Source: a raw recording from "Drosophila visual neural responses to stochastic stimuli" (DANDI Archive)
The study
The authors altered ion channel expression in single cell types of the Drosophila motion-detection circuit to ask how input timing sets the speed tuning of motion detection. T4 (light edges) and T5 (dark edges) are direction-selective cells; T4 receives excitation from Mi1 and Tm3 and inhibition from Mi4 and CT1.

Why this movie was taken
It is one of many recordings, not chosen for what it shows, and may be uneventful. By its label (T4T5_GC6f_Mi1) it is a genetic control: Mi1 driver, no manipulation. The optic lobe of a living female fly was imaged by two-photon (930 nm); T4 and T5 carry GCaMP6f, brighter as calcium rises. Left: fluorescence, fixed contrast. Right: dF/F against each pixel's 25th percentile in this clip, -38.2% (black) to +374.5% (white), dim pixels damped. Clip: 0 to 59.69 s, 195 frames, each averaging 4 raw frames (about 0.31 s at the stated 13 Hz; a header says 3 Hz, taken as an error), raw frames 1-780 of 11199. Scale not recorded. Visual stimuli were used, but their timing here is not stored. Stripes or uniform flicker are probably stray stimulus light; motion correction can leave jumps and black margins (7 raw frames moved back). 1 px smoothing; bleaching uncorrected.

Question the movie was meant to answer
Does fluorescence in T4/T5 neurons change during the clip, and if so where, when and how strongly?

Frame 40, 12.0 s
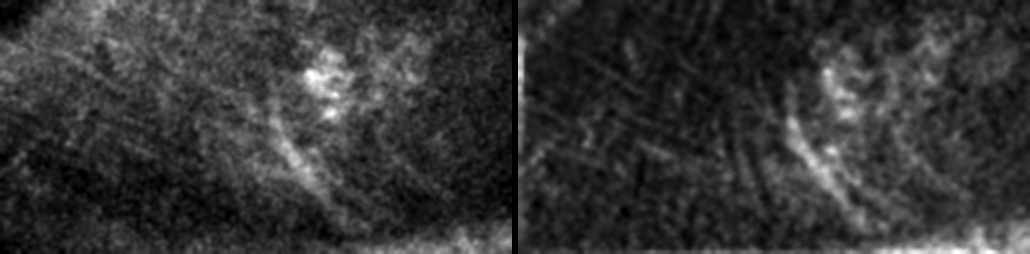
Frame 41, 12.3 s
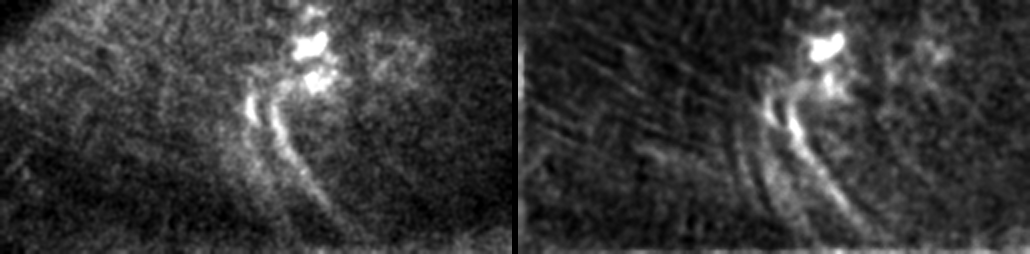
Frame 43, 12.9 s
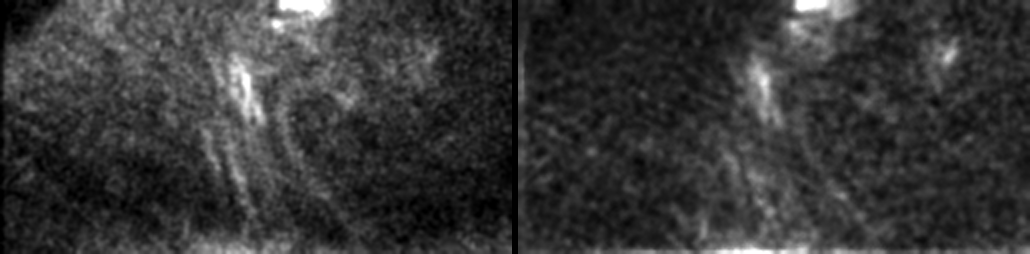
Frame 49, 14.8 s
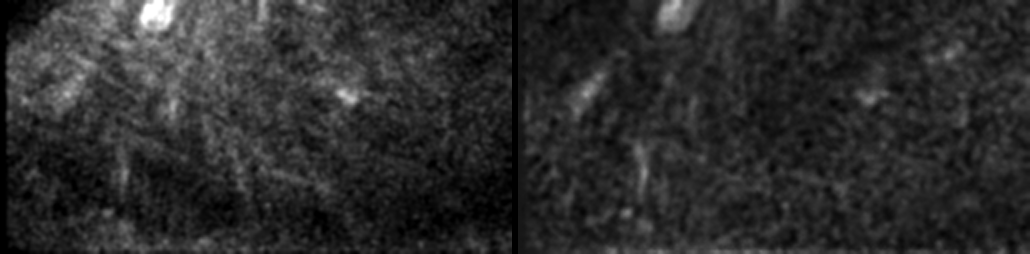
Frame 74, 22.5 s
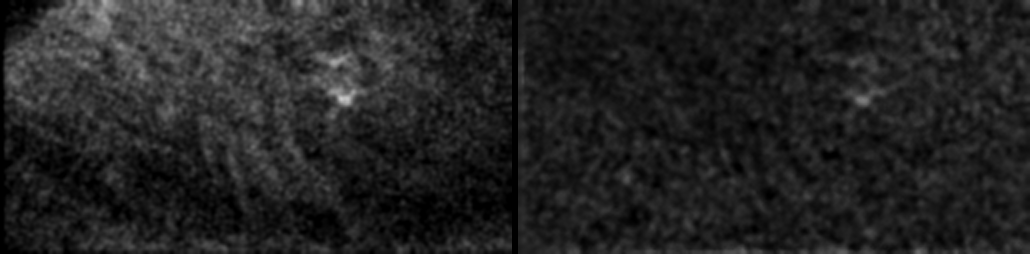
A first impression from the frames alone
Opposite sweeps light the same fibre but two displaced, parallel tracks of bright bodies. Frames: at 12.3 s and 34.2 s the curved gap fibre is strongly active at almost the same position, so the two sweeps are at a similar phase there. The bright lobed bodies are not in the same place. By eye, those at 33.8-34.2 s lie about a tenth of the imaged width nearer the dim end than those at 12.0-12.9 s. Each group moves along a steep path, and the two paths look parallel. Knowledge: T4/T5 subtypes preferring opposite directions end in different lobula plate layers. Inference: the two tracks may be two direction-specific terminal layers, while axons of several subtypes share one bundle. In support, the dark-edge-like sweep in the same direction as the first sweep (24.0 s) lights the first cluster position, and the opposite one (46.8 s) does not clearly do so. Slow GCaMP6f decay should delay fibre and bodies alike, so it does not easily explain the displacement. The notes left direction selectivity unjudged; this would be evidence for it within one recording.

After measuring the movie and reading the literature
Opposite motion lights neighbouring layers of nerve endings
In 5 of the 6 recordings examined (the sixth was too dim to judge), activity waves travelling in opposite directions lit side-by-side bands of nerve endings, and in the main recording they lit the same incoming fibre bundle, as expected from the known direction layers of the fly's motion-detecting neurons.

What could not be tested comes first. The stimulus is not logged, no layer or cell marker exists, and only one sweep of each kind is in this clip, so averaging over repeats was impossible. One test came out against: the two sweeps in the second direction are not more alike at the terminals than chance (p 0.096), because the last sweep is weak.

T4 and T5 neurons send axons to the lobula plate, where cells preferring different directions end in different layers. The first reader saw two opposite waves light the same curved fibre but two displaced tracks of bright bodies, and suggested two direction layers. The observation is confirmed and the interpretation is well supported.

After re-registration (shifts at most 3 px), the terminals lit at 12 s must be moved 30 px to match those lit at 34 s, while the fibre in the gap needs no shift, r 0.85. The fibre is a control within the same frames against drift and calcium lag. The peak projection did not create the effect: single frames show bodies 31 px apart at equal height (frames 42 and 112). The tracks are only roughly parallel in single frames, and preference is graded, not absolute. Averaging four raw frames blurs along the track, not across it. A small focus change locked to the waves is not excluded.

The first two large waves travel one way and the last two the other. The 24 s wave uses other axons yet lights the same band as the 12 s wave, r 0.66, whereas opposite waves do not match, r -0.21 and -0.04.

Five other movies were opened. Counting the main clip, 5 of 6 recordings show bands that swap with direction, robust to window choice. The sixth shows one band in both windows with too little signal. Axon regions are more alike between opposite sweeps than terminals in 9 of 9 pairs, but in two recordings many axon pixels are strongly selective, so the unselective fibre is not general.

The best explanation is subtype-specific terminal layers fed, in this clip, by a bundle mixing subtypes. The layers are inferred from position and published anatomy; the mixed bundle is inferred, and only compatible with EM showing that chiasm bundles mix cells.

None of this is new. The nearest paper opened maps T4/T5 terminals with moving edges by layer. The source paper could not be read. The finding is real, repeated within the dataset and ordinary.

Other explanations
1. Brain motion or misregistration (about 1%). Shifts at most 3 px against 30 px, with zero offset of the gap fibre in the same frames.
2. Focal-plane change during a sweep (about 4%). Quiet-period terminal structure correlates 0.87-0.95 across the clip. During the sweeps the left-fan structure correlates 0.77 between A and C, slightly below 0.81 for two quiet periods, so a small wave-locked change is not excluded. It would have to recur with direction in 5 recordings.
3. GCaMP lag or phase (about 1%). Lag acts along the track and on fibre and bodies alike; the bodies differ in x at equal height in single frames.
4. Projection, averaging or excerpting (about 1%). The peak projection did not produce it: single-frame centroids show it. The 4-frame averaging (0.31 s) blurs along the track, so it could hide fine timing but not move bodies across it. Excerpting leaves one sweep per kind and no repeats.
5. Different visual-field columns stimulated by opposite sweeps (about 2%). The shared axons argue against it; stimulus position is not stored.
6. The fibre is one population that is not selective before its terminals (about 5%). Not testable here.

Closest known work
Nearest opened paper: PMC8769539, GCaMP6f in T4/T5 axon terminals with moving ON and OFF edges, direction tuning by lobula plate layers A-D and gradients within them. Same phenomenon in more detail; it differs in having known stimuli and many repeats. Left as new: nothing in the terminals; only the unselective gap fibre, which I did not find in the passages read.
PMC7069908 (opened): review of Maisak et al. 2013 (not itself opened): each layer encodes a different direction (its Fig. 3f) and neighbouring layers can hold opposite ones.
PMC5582866 (opened): layer 1 front-to-back, layer 2 back-to-front, layer 3 up, layer 4 down.
PMC5047565 (opened): direction maps of T4/T5 terminals (Fig. 1C-D by caption).
PMC6797552 (opened): EM of the second chiasm; one bundle holds neurons of several types and columns. Compatible with a mixed bundle, but no statement found that T4/T5 subtypes share one.

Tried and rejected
Re-registration (offset survived); focus check (no large change, small one possible); lag (wrong axis); peak projection (single frames show it); window choice (40 random changes, result kept in 5 of 6 recordings); roll-null for map similarity (passes for A-B in all six and for C-D in the other five, fails for C-D in the main clip); axon boxes in other movies (9 of 9 pairs more alike than terminals, 8 of 9 less selective). Left blob moved 3 px between A and C, gap fibre 0. Windows, zones and boxes were chosen by hand after seeing the maps.

